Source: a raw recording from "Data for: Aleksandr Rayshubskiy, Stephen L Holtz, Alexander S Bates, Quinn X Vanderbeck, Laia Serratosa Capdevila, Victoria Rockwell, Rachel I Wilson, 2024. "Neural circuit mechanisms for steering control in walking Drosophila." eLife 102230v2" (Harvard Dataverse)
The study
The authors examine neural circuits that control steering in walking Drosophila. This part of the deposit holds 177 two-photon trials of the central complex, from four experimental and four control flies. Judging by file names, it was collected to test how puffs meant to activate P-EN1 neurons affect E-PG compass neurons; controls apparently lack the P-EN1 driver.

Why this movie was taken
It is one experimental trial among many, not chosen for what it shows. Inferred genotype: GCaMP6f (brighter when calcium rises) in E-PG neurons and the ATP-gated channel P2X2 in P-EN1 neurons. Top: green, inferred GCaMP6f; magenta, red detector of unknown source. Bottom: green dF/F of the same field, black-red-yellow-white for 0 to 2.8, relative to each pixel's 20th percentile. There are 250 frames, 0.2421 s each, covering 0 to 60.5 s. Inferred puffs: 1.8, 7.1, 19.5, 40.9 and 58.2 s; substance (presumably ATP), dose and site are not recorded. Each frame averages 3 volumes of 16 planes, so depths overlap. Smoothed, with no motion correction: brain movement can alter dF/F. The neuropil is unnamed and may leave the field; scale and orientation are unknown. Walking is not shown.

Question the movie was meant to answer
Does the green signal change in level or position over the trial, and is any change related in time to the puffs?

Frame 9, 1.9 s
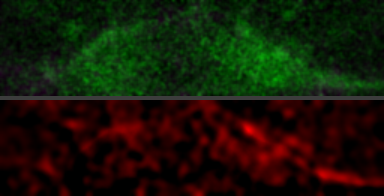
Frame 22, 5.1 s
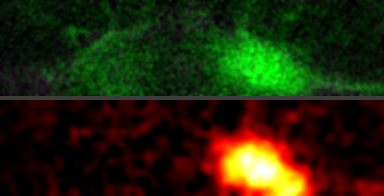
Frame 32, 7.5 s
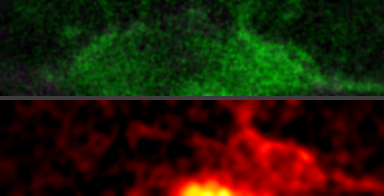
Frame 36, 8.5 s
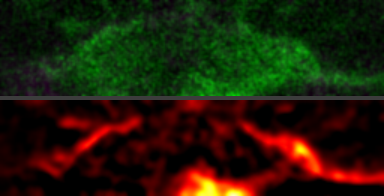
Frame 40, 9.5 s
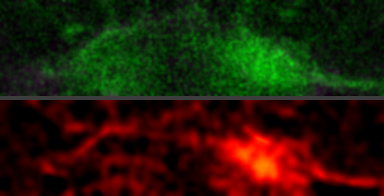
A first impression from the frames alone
Puffs call up middle E-PG activity at full strength whether or not a bump is visible beforehand. Seen: middle activity follows all five inferred puffs within about 0.6 s, beginning from a weakened bump (1.8 s), a strong bump (7.1 and 19.5 s), a halved bump (40.9 s) and almost nothing visible (58.2 s). The last response is as large as any. A pure push on an existing bump should be weak when there is little to push. Inference: P-EN1 input can ignite E-PG cells at a preferred region as well as displace a bump, perhaps because the puff reaches only some P-EN1 cells. A bump beyond the crop at 58 s remains possible.

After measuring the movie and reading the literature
Puffs light one compass spot; prior bump uncertain
In three flies, each of 15 chemical puffs meant to excite turn-signalling cells lit up nearly the same compass cells, including 6 given when little activity was in view, but part of the compass lies outside the picture, so whether it was really quiet is untested.

The test this claim most needs, a view of the whole compass ring before each puff, cannot be run here, and the nearest substitute came out against it. So the response is confirmed, but 'ignition without a bump' is not.

E-PG cells hold the fly's heading as one bump of activity round a ring; P-EN1 cells push it as the fly turns. If P-EN1 input could only push, a puff should do little when there is nothing to push.

Seen: in the main movie 5 of 5 puffs raised the same middle group from near baseline to dF/F 1.59-2.24 within 0.59-0.86 s; nothing above 0.40 occurred away from puffs. Visible activity elsewhere beforehand ranged from 0.20 to 2.96, yet peaks varied by only 14%. Across three flies, 15 of 15 puffs exceeded everything seen away from puffs, at a nearly fixed place in each fly. Six of 15 came with less than 0.4 visible beforehand and were as tall as the rest. The no-puff movie was silent, and 0 of 7 puffs in one control fly beat its spontaneous activity, though one was followed by a large rise. Movement correlates weakly.

Against ignition: with a stricter baseline only 3 of the 6 remain low. In fly 19, where most of the ring is visible, only 4% of frames look quiet, against 36-83% in the three more cropped movies, as expected if bumps there are often simply out of view. Fly 19's single low-prior puff had weak activity near the target just before. A weak residue also preceded the 58.2 s puff. Nor is independence of height shown: rho -0.08 has a bootstrap range of -0.72 to 0.57. A search for suppression by a hidden bump was uninformative.

The simplest explanation is excitation at a fixed site. The authors placed the pipette near bridge glomerulus 4 and noted that the bump tended to jump to the same location in every trial, and P-EN activation excites E-PG cells in dissected brains. The P-EN1 route itself is inferred from that, not tested in these movies.

What is left over is small: the authors discarded trials with faded bumps, so puffs onto a faint compass are not described in the passages I read. Averaging of planes and volumes blurs timing and could hide a faint bump but cannot make puff-locked rises; the crop alone could make the compass look empty. Earlier stimulation papers cited by the source could not be opened. Whole-ring traces with walking, over all puffs, would decide.

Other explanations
1. A bump was hidden beyond the crop and was replaced. This is the main rival and is strengthened by the new test. For: in fly 19, where most of the ring shows, only 4% of frames are quiet (<0.4 in all tiles), against 36%, 83% and 62% in the more cropped main, t23 and fly 22 movies, as cropping would give; fly 22 at 30.2 s began with target cells below baseline (-0.36). Its one low-prior puff in fly 19 (35.1 s) had weak activity on both sides and near the target already (0.36 in the last frame before it). Against: brightness and behaviour also differ between flies. About 0.5 for the low-prior cases.
2. A weak bump near by was displaced and boosted, for example by arousal or walking. For: weak right residue before 58.2 s; weak activity before fly 19 35.1 s; walking not shown. Against: landing place, not displacement, is fixed; control puffs did not do it reliably. About 0.2.
3. Movement or pressure. For: faint rim changes after puffs; position shifts of 1-2 px at some puffs. Against: weak correlation with shift, >2-fold local rise, none in the control. <0.03.
4. ATP or pressure acting directly on E-PG cells: 0 of 7 above spontaneous in one control fly; the paper reports rare jumps in 4 control flies. <0.05.
5. Coincident spontaneous bumps: 1 of 7 in the control shows that single low-prior events can be chance; 15 of 15 cannot. <0.01 for the set.

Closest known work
Nearest, opened: PMC12279373 (source). Same data, puffs, fixed landing place and control; differs in using only trials with visible, stable bumps. Left as new: responses when little is visible (6 of 15 puffs here), without proof that the ring was quiet.
PMC5440168, Turner-Evans 2017 (opened, passages): P-EN activation reliably evokes E-PG calcium rises in dissected brains; differs by ex vivo, whole population, no bump readout. This already makes P-EN-alone excitation expected.
PMC6150698, Franconville 2018 (opened, passages): strong P-EN1 to E-PG functional connection; a screen, not local puffs in a living fly.
PMC10881393 (searched, no match).
Green 2017 and 2019, cited by the source for P-EN stimulation: not opened (two guessed ids unavailable); they may report this. Kim 2017 (new bumps by optogenetics): recalled only.

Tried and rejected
Evidence against my reading, all reported: (a) quiet frames are 4% in the least cropped movie and 36-83% in more cropped ones; (b) only 3 of 6 low-prior puffs survive a stricter baseline; (c) the fly 19 low-prior puff, which I first treated as the best case, had weak activity near the target; (d) bootstrap range of rho is wide; (e) in fly 22 prior and peak anticorrelate (rho -1, n=4), but its prior lies next to the target; (f) one control puff of 7 was followed by a large rise; (g) suppression of silent regions as a hidden-bump marker gave no usable change even with a visible bump. Excluding the frame that straddles each puff did not change the result. Projection and averaging: each frame averages 3 volumes and 16 planes, which blurs onset (about 0.24 s) and could merge depths, lowering contrast of a faint prior bump; it cannot create puff-locked rises. Cropping could by itself produce the 'nothing beforehand' appearance. Not run: other control movie, no-puff fly 19 movie (5-movie limit reached).

